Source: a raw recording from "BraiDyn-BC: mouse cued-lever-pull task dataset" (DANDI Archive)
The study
Water-restricted, head-fixed mice learned over 15 sessions to pull a lever with the right forelimb within 1 s of a tone and hold it for a water drop, while the dorsal cortex was imaged. The collection was made to relate cortex-wide activity to movement and learning; nobody chose this clip for what it shows.

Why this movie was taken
It is training day 13 of 15, awake female VGluT1-Cre::Ai162 mouse, 127 days old. GCaMP6s in excitatory neurons reports population calcium, not single cells, through the intact skull. Left panel: blue-excited fluorescence, fixed contrast. Right panel: blue minus violet dF/F (reduces blood-flow signals; some remain on vessels), against each pixel's 25th percentile, -5.5% (black) to +22.9% (white). Olfactory bulbs top, visual cortex bottom, left hemisphere left. 199 frames, 0-59.4 s, each averaging 9 raw frames (about 0.3 s). No spatial scale. Tones (0.2 s): 3.8, 24.7, 37.8 s (successful pulls); 19.3, 32.7, 55.5 s (pull too short). Water: 4.1, 25.4, 38.1 s. Pulls and licks also occur between tones; longest pulls 25.2-27.8 and 37.9-40.2 s. Body movement is highest in the 2 s bins from 4 and 26 s.

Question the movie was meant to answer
Does cortical activity change around tones, pulls, licks, water or other movement, and if so where and when?

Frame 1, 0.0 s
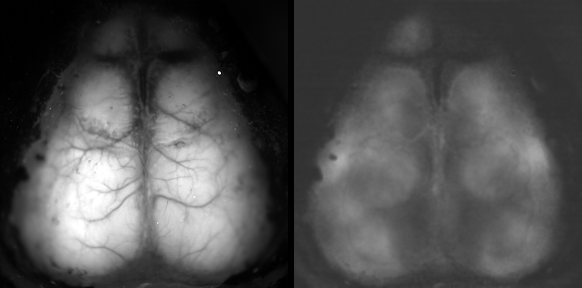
The dorsal cortex of an awake, head-fixed mouse is at work here, with both hemispheres meeting at the midline sinus, olfactory bulbs in front and visual cortex behind. Excitatory neurons carry GCaMP6s, which brightens when spiking and synaptic input let calcium in. Each patch pools many cell bodies and processes, and the slow decay of the indicator blurs activity over about a second. Normally, frontal motor areas help plan and drive forelimb and tongue movements, somatosensory areas receive touch and body feedback, and callosal and thalamic links keep the hemispheres largely in step. The experiment asks how a trained, thirsty animal's cortex changes around tone, right-forelimb pull and water.

Nearly 4 s before the first tone, the cortex is moderately active rather than silent. Calcium sits modestly above its low reference in frontal cortex, in rounded central territories that probably include limb somatosensory cortex, and in posterolateral, probably visual, cortex, with the strongest patches at the lateral margins. Medial posterior cortex, probably retrosplenial, stays lower. The pattern is broadly mirrored across the hemispheres, as expected of ongoing, state-related activity, though the left bulb exceeds the right. The streak along the midline follows the sinus, so it is probably residual blood signal. One frame cannot tie this to a behaviour.

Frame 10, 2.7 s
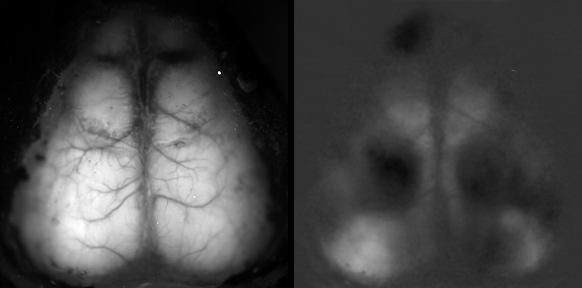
Before any tone, the cortex moves from broadly shared activity to a divided pattern. Limb somatosensory cortex, probably, quiets first on the left, falling below its low reference by 1.8 s, with the right following by 2.4 s. Calcium then rises in medial frontal cortex, probably secondary motor, and in paired bands beside the midline, probably cingulate-retrosplenial cortex. These bands flank a dimmer sinus, so cortical activity explains them better than residual blood signal.

Posterior cortex, probably visual, follows its own course: a medial focus strengthens on the left by 1.8 s, then activity spreads laterally and recovers more weakly on the right. The left bulb drops from high to low.

Less limb feedback during a still pause could quiet somatosensory cortex while internally driven midline networks rise; opposed activity of this kind is known from other widefield studies. Preparation for the tone is possible, but an unlisted movement or spontaneous fluctuation fits equally well.

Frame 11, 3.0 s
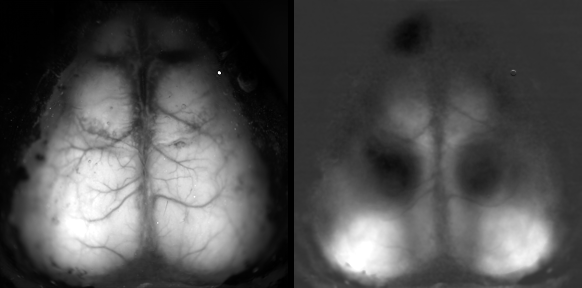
Visual cortex in both hemispheres surges within about 0.3 s, still 0.8 s before the tone, so the sound cannot have caused it. Excitatory neurons there probably fire together: calcium on the left nears the top of the display range, while the right, patchy a moment earlier, fills in and almost catches up. This size and speed fit synchronous spiking better than blood flow, and surface vessels stay dim against the brightening tissue.

The near-mirror pattern suggests a shared drive, with thalamic input and callosal links as candidates. A change in visual input, an eye movement or a spontaneous, state-related burst could each start it; the frames cannot separate them.

Retrosplenial cortex beside the midline rises more modestly, perhaps through its connections with visual areas. Limb somatosensory cortex stays low, more deeply on the left, and frontal cortex barely changes, so this is a posterior event rather than cortex-wide arousal.

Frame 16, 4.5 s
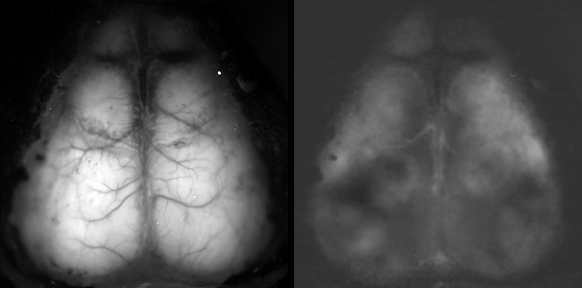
The cortex switches from a posterior-midline state to an anterolateral one around the tone (3.8 s), successful pull and water (4.1 s). The visual burst is already fading by 3.3 s, so its decay begins without the tone. Retrosplenial cortex strengthens briefly, while limb somatosensory cortex sinks to its lowest at 3.6 s, deepest on the left.

By 3.9 s these depressions are filling and medial frontal activity is waning. Bilateral lateral frontal cortex and its lateral margins then rise by 4.2 s and strengthen by 4.5 s, probably including orofacial sensorimotor areas. Limb cortex recovers, leaving a low strip laterally on the left, perhaps barrel cortex. The left bulb also recovers.

Returning limb feedback and licking could drive this shift, though tone, pull, reward and movement overlap. The stronger right side argues against right-forelimb drive alone, which should favour left cortex. Midline vessels brighten intermittently, probably from motion or residual blood signal.

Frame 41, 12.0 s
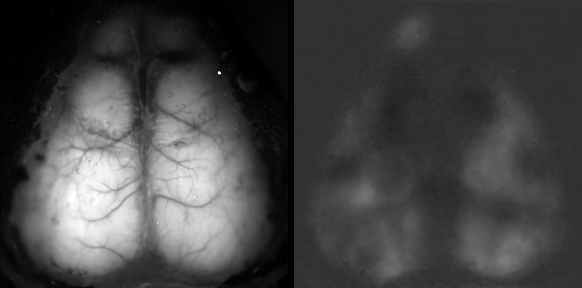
After the reward, activity moves out of the lateral frontal areas into limb somatosensory cortex, then back to visual cortex. By 5.7 s the paired limb territories have risen on both sides while frontal activity recedes, which fits body feedback. Body movement stays above the session average until 10 s, and the mouse pulls and licks without a cue at 7.0-8.1 s and again near 8.8 s. Right lateral frontal and probable orofacial cortex brighten again at 7.2 s, and limb calcium is highest at 8.1-8.4 s, about 10% on the left, so these uncued pulls probably sustain it. The bilateral pattern again argues against right-forelimb feedback alone.

Visual cortex mostly does the opposite, falling below its reference on the left by 5.7 s and on both sides by 6.3 s, then rising at 9.6 s to a peak at 10.2 s as limb cortex quiets. That rise precedes the next pull (10.6 s), so the pull did not cause it. Changing arousal or network competition could explain the alternation; neither is measured here.

By 12.0 s the hemispheres diverge: right limb and visual cortex are active, while the left keeps mainly a focus beside limb cortex, perhaps posterior barrel or parietal cortex. With no tone or water since 4.1 s, these shifts reflect uncued behaviour or internal dynamics.

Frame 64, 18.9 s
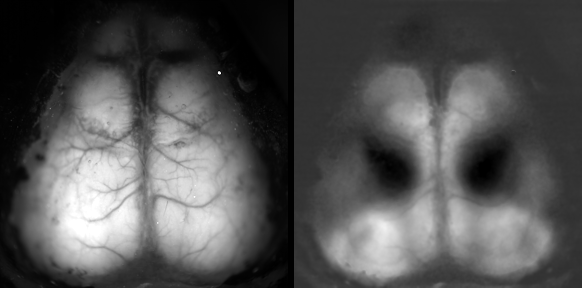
The cortex re-forms the divided state seen before the first tone, now 0.4 s before the 19.3 s tone and more strongly, with limb somatosensory cortex quiet while frontal, midline and visual cortex are active. The tone cannot have caused it.

The state comes and goes three times here. Visual cortex sinks at 12.6-12.9 s, then medial frontal, retrosplenial and visual cortex are active together at 13.5-13.8 s around limb cortex near its reference. An uncued pull starts at 13.9 s, and limb and probable orofacial calcium join a broad rise by 14.7 s while visual cortex keeps brightening along its posterior edge. Both limb territories fall below reference by 16.2 s. A visual burst, larger on the right, jumps up at 16.5 s with a modest midline rise and is gone by 17.1 s, two seconds before the tone. At 17.7-18.3 s frontal and midline cortex are also low. Visual cortex fires again at 18.6 s, and medial frontal and retrosplenial cortex follow at 18.9 s, so limb quieting precedes both bursts but does not hold the midline active.

Stillness probably explains the quiet limb areas, since body movement is 0.3 of average at 16-18 s, while shared thalamic or neuromodulatory drive could recruit the rest. The state precedes an uncued pull as well as tones, so readiness to act or a still pause fits at least as well as tone anticipation. The sinus stays dim between active bands, arguing against blood signal alone.

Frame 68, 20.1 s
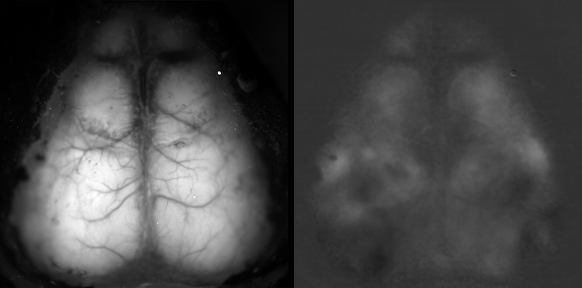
The cortex leaves its divided waiting-like state around the 19.3 s tone and short pull, and takes on a weaker version of the anterolateral pattern seen after the first tone. Visual cortex has already lost much of its calcium by 19.2 s, at about tone onset, so its burst may again be ending by itself. Retrosplenial and medial frontal activity fade more slowly, while limb somatosensory cortex climbs back from its trough through 19.5 s.

By 19.8 s the lateral margins, probably orofacial sensorimotor cortex, begin to rise, first more clearly on the right. By 20.1 s both are active, a ring of activity surrounds a quieter core in left limb or barrel cortex, and left posterior visual cortex dips below reference.

No water came this time, so reward is not needed for this shift; the tone, the pull attempt, licking or other movement remain candidates. The missing reward or shorter pull may explain its weakness. Midline vessels flare at 19.5 s, probably from motion or blood signal.

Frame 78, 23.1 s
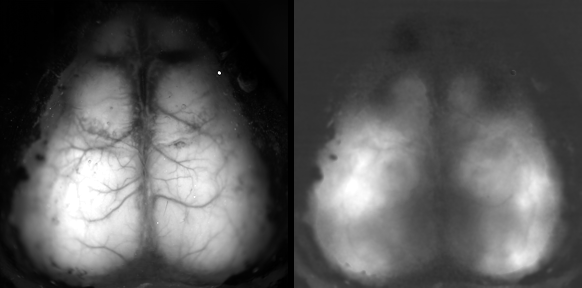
Activity first passes from the lateral sensorimotor margins to limb somatosensory cortex, then expands into a large posterolateral surge. By 20.7 s both limb territories rise, the left more broadly, while lateral frontal cortex fades, sinking below reference by 21.0 s. This repeats the order seen after the first tone, now without water, so reward is not required; feedback from the short pull or later movement is a likely drive.

From about 21.3 s a band extends from limb cortex into probable barrel cortex, clearest on the left. Barrel and lateral cortex fill in on both sides by 22.2-22.5 s, and by 23.1 s the left barrel focus is brightest, at about 22%, with raw fluorescence also up. Right visual cortex leads the left in brightening, while retrosplenial cortex stays low and the left bulb drops. No pull or lick is recorded after 20.0 s and body movement is only 0.7 of average from 22 s, so forelimb action or licking is an unlikely cause. Whisking with raised arousal could explain this spread, but neither is measured.

The surge precedes the 24.7 s tone and, with limb areas active, differs from the earlier pre-tone states, weakening any fixed waiting signature.

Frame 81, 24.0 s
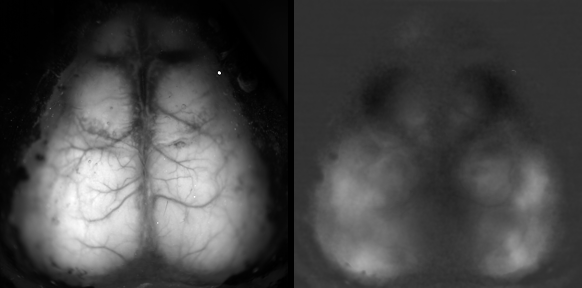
The posterolateral surge loses more than half its barrel calcium within about 0.6 s, while lateral frontal cortex goes progressively quieter. At 23.4 s left barrel cortex, as provisionally identified, is still near its peak and the posterior edge of left visual cortex is just catching up with the right. Both sides then fade together, barrel cortex first and visual cortex mainly by 24.0 s, and raw fluorescence falls too. So broad and quick a decline suggests that firing dropped sharply across the region and GCaMP6s is following with its usual lag. The left barrel focus loses its lead, leaving weaker, more symmetrical barrel and visual patches plus the right limb territory.

Lateral frontal cortex sinks below reference, first more deeply on the right, then on both sides. The last lick was at 20.0 s, so licking stopping now cannot explain this; less orofacial movement of another kind, or competition with the active posterior areas, remains possible. The low areas lie outside the surge, which argues against a simple blood-flow aftereffect. Retrosplenial cortex also dims, so 0.7 s before the 24.7 s tone the earlier frontal-midline pre-tone state is absent.

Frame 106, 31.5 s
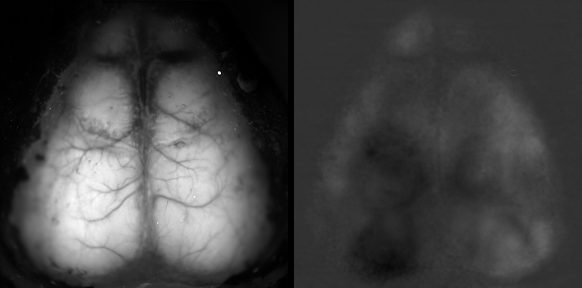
The cortex takes on the anterolateral pattern again with the 24.7 s tone, long pull and water, then holds limb activity for several seconds before dropping it. At 24.6 s both limb territories are near reference and lateral frontal cortex is still below it. By 25.2 s, as pulling and licking begin, both have risen on both sides. Lateral frontal and probable orofacial areas peak at 25.8 s, about 13-16% along the margins, consistent with licking. Visual cortex dips by 26.1 s but then partly recovers, and the right stays active until about 29 s.

Limb somatosensory cortex is about equally active on both sides through most of the hold. The left leads clearly only around release, at 27.9-28.2 s, so right-forelimb feedback alone does not fit, and strong body movement overlaps. Limb calcium wanes by 29.4 s, then the right territory rises again to nearly 10% at 30.3 s with right orofacial cortex active. No pull or lick is recorded then, so other movement probably drives it. Visual cortex sinks meanwhile, deepest on the left at first and on both sides by 31.2 s.

By 31.5 s limb activity has collapsed, below reference on the left, while right visual cortex recovers. Limb quieting again precedes a tone (32.7 s), but without the frontal-midline surge so far. Midline vessels flare and fade, probably with motion or blood flow.

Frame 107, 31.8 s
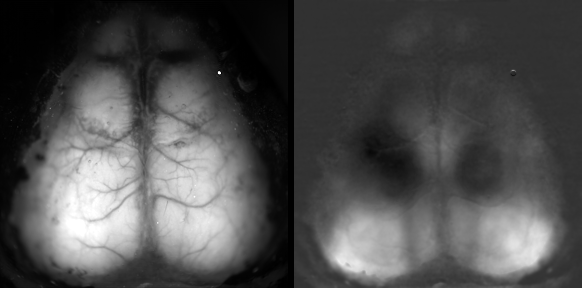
Visual cortex in both hemispheres fires another sudden burst, 0.9 s before the 32.7 s tone, so the sound again cannot have caused it. Within about 0.3 s left visual cortex climbs from below reference to about 15%, nearly matching the right at 17%, which had already begun recovering. Such different starting points converging on a near-mirror peak favour a strong shared drive, perhaps thalamic, visual or eye-movement related, over slow spread from one side. Raw fluorescence also rises posteriorly, supporting a real calcium increase.

Retrosplenial cortex and the more anterior midline bands rise more modestly, while both limb territories sink further, deepest on the left. Lateral frontal cortex and the left bulb dim, so arousal is not lifting the whole cortex. The divided pre-tone state is thus returning, with limb quieting again leading. Body movement is below average, and the pattern resembles 3.0 s closely, which strengthens a link with still waiting, although the 24.7 s tone came without it.

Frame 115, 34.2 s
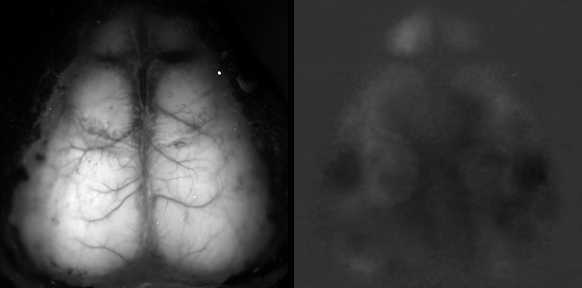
The divided waiting-like state peaks at the 32.7 s tone, then breaks down around the failed pull. The visual burst has lost much of its calcium by 32.1 s, and central visual cortex is below reference on both sides by 32.7 s, deepest on the left, so it again ends without the tone, probably as firing stops abruptly. Retrosplenial and medial frontal bands outlast it, while the limb depression deepens and spreads into lateral frontal and barrel cortex on both sides. Three of four tones so far meet this frontal-midline state, which keeps waiting plausible without proving it.

By 33.0 s the depressions refill and visual cortex partly rebounds. Lateral frontal cortex rises by 33.3 s as the limb lows shrink to small cores. After the pull at 33.2 s left limb cortex becomes modestly active by 33.6-33.9 s, while the right only regains its reference, a left lead that fits right-forelimb feedback. This weak sequence, without water, resembles the earlier short pull. By 34.2 s most areas are quiet, retrosplenial cortex is low, paired lateral lows, perhaps barrel cortex, remain, and the left bulb rises. The midline flare at 33.0 s follows vessels, so it is probably motion or blood signal.

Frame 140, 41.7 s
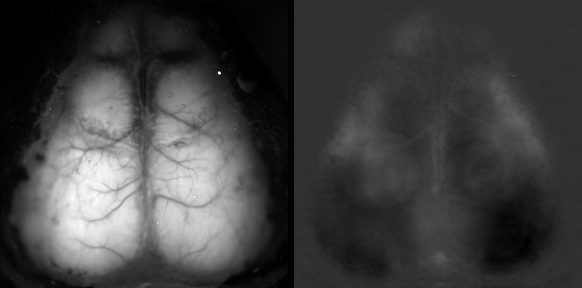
The cortex enters the divided waiting-like state for a fourth time in five tones, then swings to limb activity during a long rewarded pull. At 35.4 s limb somatosensory and visual cortex rise together, so they do not always oppose each other. Visual cortex then drops by 36.6 s, deepest on the left, as limb calcium falls too.

From that low, visual cortex fires again at 36.9-37.2 s, reaching about 11% on both sides as medial frontal and retrosplenial cortex rise with it, at least 0.6 s before the 37.8 s tone. Body movement is only 0.1 of average, so the animal is almost still. At the tone the pattern is already fading slightly around low limb cortex, this time deepest on the right.

As the pull begins, left limb cortex jumps from below reference to about 6% by 38.4 s, while the right reaches only 2% and does not match it until 39.9 s. This left lead is the clearest case yet for right-forelimb feedback, with bilateral movement or callosal input adding the right side later. Left limb calcium peaks at 40.5 s, just after release. By 41.4 s it has nearly gone and visual cortex is lowest on both sides. At 41.7 s, as a short pull and licking start, the probable orofacial margins brighten and left visual cortex begins to recover. Midline flares follow vessels.

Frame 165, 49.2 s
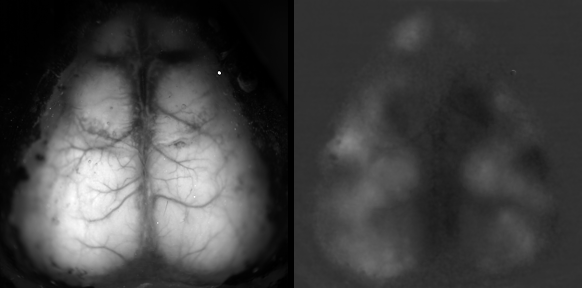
The cortex enters the divided, waiting-like state without a tone nearby, nearly 8 s after the last one and 10 s before the next, but just before an uncued pull. At 42.9 s lateral frontal, probable orofacial and limb cortex are active together, as the mouse licks and then pulls at 43.0 s. By 44.1 s frontal activity wanes while limb cortex stays up, mainly on the right, and visual cortex sinks deeply on both sides.

By 45.6 s this has reversed: limb cortex is quiet and medial frontal and retrosplenial bands flank a dim sinus. Body movement is 0.2 of average. Right visual cortex is brightest along its posterior edge, while the left keeps a low core, so shared drive need not recruit both sides equally. This weakens tone anticipation as the sole cause; a still pause fits better, and readiness to pull may favour it.

The pull at 46.0 s and the licks after it bring limb cortex up again, the left first, as midline cortex falls. That rise fades by 47.7 s. A second then spreads from limb into barrel and left orofacial cortex, peaking at 48.6 s without a recorded pull or lick, so whisking, grooming or another movement may drive it. At 49.2 s it is fading, visual cortex is modestly active and a left lateral, perhaps orofacial, focus stands out. The left bulb dims in the divided state and recovers by 48.0 s, perhaps with changed sniffing.

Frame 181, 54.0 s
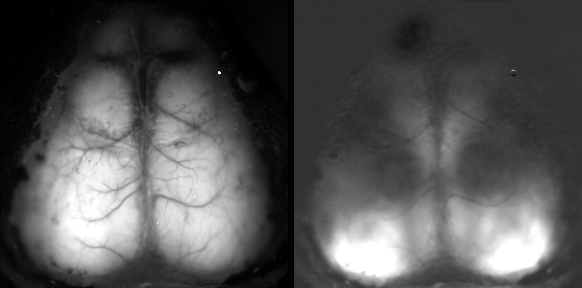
Visual cortex in both hemispheres fires its strongest burst so far, 1.5 s before the 55.5 s tone, completing another divided state. The first attempt is brief: by 50.1 s limb cortex is low, medial frontal bands rise and right visual cortex activates largely alone. An uncued pull and lick at 50.6 s end it. A broad rise reaching the lateral margins follows at 50.7 s, then limb cortex takes over on both sides by 51.3 s, stronger on the right, so right-forelimb feedback alone cannot explain it.

At 52.5 s right visual cortex is deeply depressed while a medial focus is active on the left. Medial frontal and retrosplenial bands strengthen by 53.1 s, and by 54.0 s both visual areas exceed the display range. Raw fluorescence also rises and vessels stay dim, supporting synchronous spiking. Unequal starts converging again favour shared drive.

Limb calcium had already fallen to near reference by 52.2 s, before the midline rose, so limb quieting again leads, and body movement is only 0.2 of average from 52 s. Limb cortex then stays at or slightly above reference through the burst, so a deep limb low is not required. The left bulb dims again, perhaps with changed sniffing.

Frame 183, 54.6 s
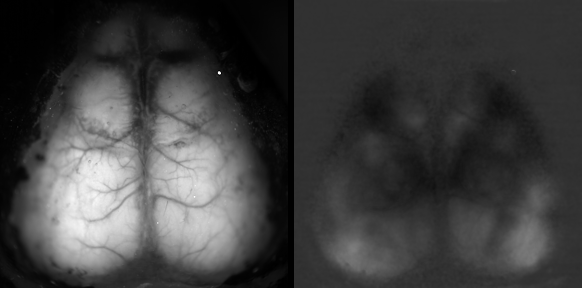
The visual burst collapses within about 0.6 s and the divided state goes with it, 0.9 s before the 55.5 s tone. Neither the tone nor the pull that follows it can have ended this burst. By 54.3 s visual calcium has fallen by almost half on both sides and retrosplenial calcium by a similar share, while the medial frontal bands persist. By 54.6 s the midline bands have shrunk to small medial frontal patches near reference, whereas visual cortex still keeps about 5%. Here, unlike at the earlier tones, the midline does not outlast the visual burst.

Limb cortex slips below reference, its low joining across the midline, and lateral frontal cortex drops below reference on both sides. Excitatory firing probably fell sharply across the cortex, perhaps through recurrent inhibition or withdrawn thalamic drive. Residual blood signal may steepen the apparent fall, which is fast for GCaMP6s. Weak activity remains in lateral visual cortex, stronger on the right, and the left bulb recovers by 54.3 s.

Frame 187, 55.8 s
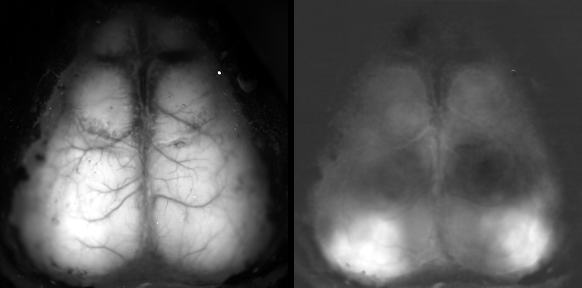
Visual cortex goes from a deep low to a second bilateral burst around the 55.5 s tone, so the collapse was a pause in the divided state rather than its end. Calcium keeps falling through 54.9 s, and by 55.2 s central visual cortex is far below reference on both sides. Medial frontal patches, however, are already brightening slightly, before the tone.

By 55.5 s visual, medial frontal and retrosplenial cortex are active around low limb cortex, deepest on the right. At 55.8 s left visual cortex reaches the top of the display range and the right comes close, with raw fluorescence also up.

Two bursts about 1.8 s apart with a trough between suggest slow, synchronous cycling, probably rebound under shared thalamic or recurrent drive. The tone may have triggered or strengthened this one, since 0.3 s averaging blurs the order, but earlier bursts faded at tones.

Lateral frontal cortex recovers, and left limb cortex rises above reference while the right only reaches it, fitting the right-forelimb pull that began at 55.7 s. Thin midline flares follow vessels, so motion or blood signal probably contributes there.

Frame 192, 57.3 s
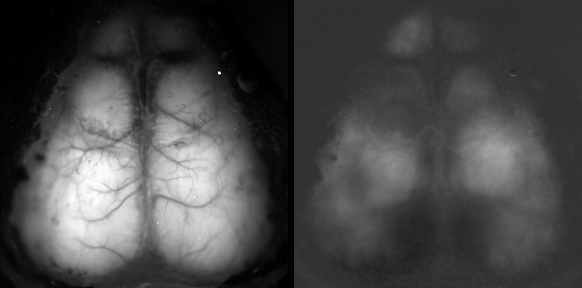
The cortex leaves the divided state after the 55.5 s tone and short pull, handing activity from visual to lateral frontal and then limb areas. Lateral frontal cortex and the lateral margins, probably orofacial, rise by 56.1 s, more strongly on the right. Limb lows fill by 56.4 s, the left first, and the right overtakes by 56.7 s and stays brighter through 57.3 s as frontal activity fades. This third unrewarded trial repeats the order again, so water is not required; movement and returning body feedback are likely drives. Right-forelimb feedback could explain the early left lead but not the stronger right side that follows. A dimmer lateral core, perhaps barrel cortex, remains on the left.

Visual calcium fades over more than a second, more gradually than after 54.0 s, as expected if firing wanes and GCaMP6s decays. Strong inhibition or blood signal may have hastened the earlier fall. Retrosplenial and medial visual cortex sink below reference by 57.3 s. The left bulb rises from 57.0 s, perhaps with sniffing. The midline flare at 56.1 s follows vessels, probably motion or blood signal.

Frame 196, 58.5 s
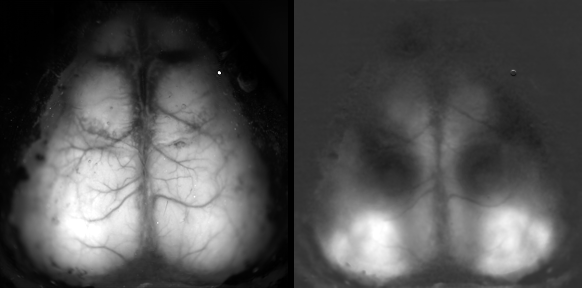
The cortex swings back from limb activity to the divided state within about a second, 3 s after the last tone, so no tone is needed to start it. Both limb territories hold calcium at 57.6 s and fade by 57.9 s, probably as movement and body feedback end; body movement drops from 1.6 to 0.3 of average after 58 s. Small lateral foci in visual cortex, stronger on the left, already rise then, beside deeply quiet medial visual and retrosplenial cortex.

Both visual areas are clearly active at 58.2 s, while limb calcium is only near reference. By 58.5 s the left exceeds the display range and the right comes close, and medial frontal and retrosplenial bands join as limb cortex drops below reference, deepest on the left. Visual firing therefore leads the midline and the deep limb depression here, although limb decline had begun. Vessels stay dim, supporting calcium, but residual blood signal may deepen the limb fall.

This burst follows the last by 2.7 s with a limb-active phase between, weakening the regular cycling I suggested. The left bulb falls below reference again.

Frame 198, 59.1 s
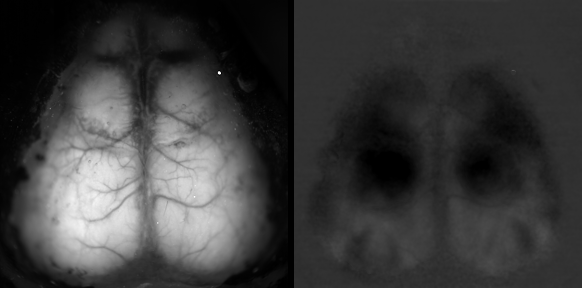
The divided state breaks down as visual firing collapses within about 0.6 s, much as after 54.0 s but with no tone since 55.5 s, so bursts can end without one. Visual calcium has already fallen by about 60% at 58.8 s, while the medial frontal bands hold and retrosplenial cortex loses less than a fifth; by 59.1 s they too are near reference. Midline networks briefly outlast the visual burst here, which they did not at 54.6 s.

By 59.1 s small lows open inside both visual areas, within the territory that had just fired hardest, while weak calcium remains around them. Recurrent inhibition or synaptic depression after synchronous firing could do this, as could withdrawn thalamic drive. Residual blood signal probably exaggerates so steep a fall for GCaMP6s.

Limb somatosensory cortex keeps sinking, reaching the display floor on the left, and lateral frontal cortex drops on both sides. Body movement is 0.3 of average from 58 s, so continued stillness fits. The left bulb returns to reference.

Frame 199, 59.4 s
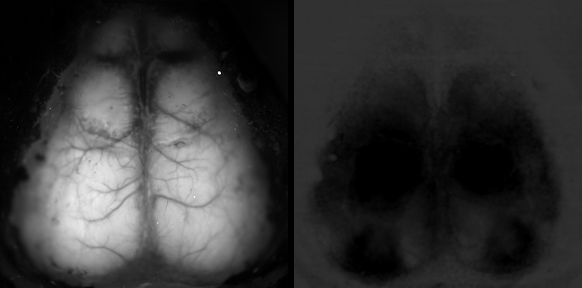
Excitatory activity now falls across nearly the whole dorsal cortex, turning the end of the visual burst into the deepest cortex-wide low of the recording. The right limb territory, which held only a small deep core at 59.1 s, catches up with the left. Both now sit at the display floor, so their true depth is hidden. The lows inside visual cortex deepen and widen on both sides, and medial posterior cortex, medial frontal cortex and the lateral margins drop below reference. Lateral frontal cortex, already low at 59.1 s, changes little. Raw fluorescence also falls slightly.

So broad a fall suggests shared withdrawal of excitatory drive, perhaps thalamic or neuromodulatory. Local inhibition after the burst may add to it in visual cortex, but cannot alone explain the deepest lows, which lie in limb cortex that had not been firing. Residual blood signal could exaggerate its speed. It resembles the 55.2 s trough, which a burst followed, but recording stops before any rebound. Calcium below a 25th-percentile reference means reduced activity, not absent spiking.

